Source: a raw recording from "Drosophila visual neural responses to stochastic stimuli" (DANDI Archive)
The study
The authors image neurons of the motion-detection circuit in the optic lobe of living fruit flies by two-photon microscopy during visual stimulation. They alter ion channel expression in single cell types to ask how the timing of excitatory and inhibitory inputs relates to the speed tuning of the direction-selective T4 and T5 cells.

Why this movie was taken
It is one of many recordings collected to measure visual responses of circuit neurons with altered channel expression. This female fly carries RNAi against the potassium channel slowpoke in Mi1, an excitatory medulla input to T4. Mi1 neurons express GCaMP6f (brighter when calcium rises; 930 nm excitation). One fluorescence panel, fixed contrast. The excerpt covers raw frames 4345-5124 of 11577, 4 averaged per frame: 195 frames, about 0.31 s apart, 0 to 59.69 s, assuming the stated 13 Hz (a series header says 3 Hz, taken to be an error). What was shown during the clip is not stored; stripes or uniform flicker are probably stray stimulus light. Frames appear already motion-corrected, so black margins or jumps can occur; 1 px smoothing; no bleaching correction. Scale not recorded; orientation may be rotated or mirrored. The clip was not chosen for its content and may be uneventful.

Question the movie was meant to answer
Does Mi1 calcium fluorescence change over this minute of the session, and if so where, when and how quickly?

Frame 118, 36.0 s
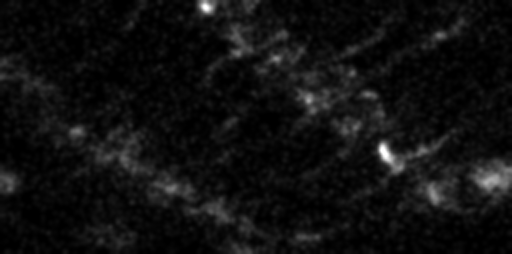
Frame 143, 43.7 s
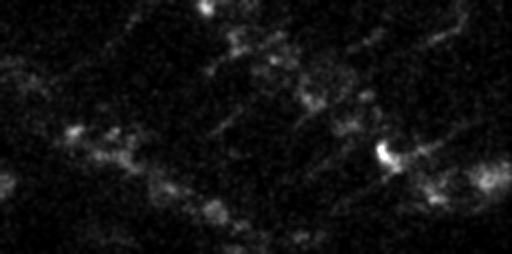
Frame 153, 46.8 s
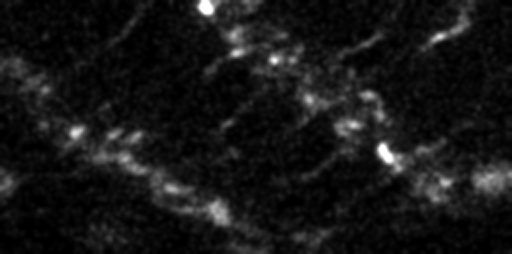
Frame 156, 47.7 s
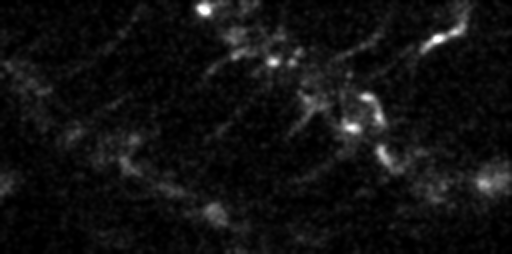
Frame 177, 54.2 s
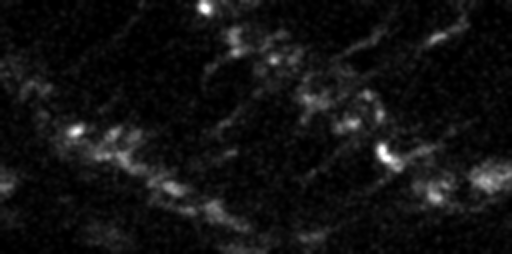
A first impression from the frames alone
Neighbouring Mi1 structures appear to take turns in a repeated order within episodes. At 44.3-45.8 s the brightest spot and the end cluster beside it are strong while the compact spot and curved neurite are modest. All are bright at 46.8 s. By 47.7 s the curved neurite, compact spot and thick outer neurite are vivid while the brightest spot has dimmed and the end cluster is diffuse. A similar order appears near 16.6-17.2 s, from 24.9-25.5 to 27.1 s, and from 54.5 to 57.8-58.8 s. Pure shared drive, or a uniform change of focus, should not give the same ordering each time. Adjacent columns could have different receptive-field timing, such as a patterned stimulus reaching them at different phases, or different calcium clearance if the knockdown varies between cells. The late group sits between early structures, so this is not a simple sweep along the band. The ordering comes from selected frames and has not been measured as lags.

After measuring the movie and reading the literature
Neighbouring fly visual cells brighten at different times
In one fly, calcium in visual neurons rose and fell about every ten seconds, and in four of six rises one small group of structures clearly brightened later than its neighbours, perhaps because it was viewing a different part of a stimulus that was not recorded.

The missing tests come first: no stimulus log, receptive-field map, red marker or raw 13 Hz trace was available, and the source paper could not be opened. The cause is therefore untested.

Mi1 neurons relay light increments to T4 motion detectors, one per visual column (established knowledge). The first reader saw a bright spot and end cluster light up before a compact spot, curved neurite and outer neurite. In the headline episode this is plain: z is 1.26 early and -0.60 late in frame 150, and -1.01 and 3.85 in frame 156.

All episodes recur every 10.0 s, which the reader missed. Across six such cycles in this one fly, the late group clearly follows in four (best lags 2.15-3.08 s), barely in one (0.31 s) and is tied in one (0 s). Centroids favour the same order in 6/6 cycles, mean 1.48 s, but the tied cycle reverses if the window starts 2 s later. Fast transients are shared. The order is real but variable, and strict turn-taking is not supported.

Unselected spots support a stable timing pattern: 15/15 pairs of cycles agree, mean correlation 0.65. A movie without any cycle gives 7/15 and 0.19, although its split-half score can reach 0.85, so that score alone proves little. Surrogate p values are only about 0.02, for groups chosen after viewing.

The late parts form a ring-shaped arbor and a neurite in line with it and vary together at 0.94-0.96; that they are one column is inferred. The timing map is patchy, not a sweep. Slow clearance explains at most 24% of late variance. Different receptive fields meeting a cyclic stimulus is the favoured account (about 55%); column-specific adaptation or an offset response is the main rival.

Could processing have made it? Averaging four raw frames to 0.31 s blurs lags below one frame, not lags of 1-3 s. One-pixel smoothing mixes only adjacent pixels, and the single plane cannot exclude axial shift. Lateral shifts are small and background is unrelated. The one-minute excerpt of a 15-minute session limits the test to six cycles, so the order may not hold throughout.

It did not repeat at this strength in any of five other movies, including both other slo RNAi flies (0/5); nothing ties it to slowpoke. A near-10-s cycle was clear in two of the five. The nearest opened paper locates each Mi1 receptive field and shows stimulus context altering time-course, so location-dependent timing is expected. What remains new is one fly's variable lag, of low interest without the stimulus log.

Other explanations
1. Column-specific gain, adaptation or offset response to the same stimulus: about 20%. For: late activity peaks near the end of the raised phase and changes size between cycles. Not separable without the stimulus.
2. Chance, event sampling or selective choice: about 10%. For: groups chosen after viewing, surrogate p about 0.02, clear lag in only 4/6 cycles, and a movie with no 10-s cycle (rec_15982608) still reaches split-half rho 0.85 for some splits (mean 0.63). Against: 15/15 cycle pairs agree in main versus 7/15 there.
3. Slower clearance or a delayed copy, for example uneven knockdown: about 10%. For: fast components trail by up to one frame (r 0.25-0.30 at +1 versus -0.22 to 0.05 at -1). Against: an early pair, lowmid-bright, trails similarly (0.38 versus 0.16); the best exponential-plus-delay model explains R2 0.24 of the late trace, unfiltered 0.08. A nonlinear version was not tested.
4. Focus, motion, clipping, stray light: about 3%. Against: sub-pixel typical shifts, flat relation to background, unclipped structures agree. Axial motion untested.
5. Spontaneous rhythm or behavioural state: about 2%. Against: best fit of 10.0 s in two flies.

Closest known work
Nearest opened: PMC10256145 (passages opened). Same: GCaMP6f in Mi1, each cell's receptive field located before testing, and stimulus context changes response time-course. Differs: no between-column order, no slo RNAi, stimulus known. Left as new: only this one fly's variable between-column lag inside a 10-s cycle. PMC6823504 (passages opened): several Mi1 cell ROIs at about 13 Hz with 10-min full-field stochastic flicker; voltage and glutamate indicators, no stagger in the passages read. PMC11450186 (passages opened): luminance gain control in Tm cells; little on Mi1 returned. PMC7485980 (passages opened): serotonin effects on lamina neurons; not the same effect. PMC5435463, PMC8371135 (not opened): T4 and T5 inputs. PMC9474608: could not be opened.

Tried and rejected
Linear clearance/delay model (R2 0.24 at best). Lateral motion, background and clipping. Aligning cycles across flies by absolute frame number: phases 9.1, 2.5, 0.2 s, uninformative with unknown start times. Frozen-stimulus repeat of fast components: weak (0.22, 0.08). Identity-shuffle p values discarded because a movie with no cycle also gave p near 0. Split-half rho alone discarded as decisive because rec_15982608 reached 0.85. Antiphase pair in rec_15982978 rejected: shifts reach 11.8 px. Common-signal residual correlation judged biased negative; it peaks at zero lag, -0.40.

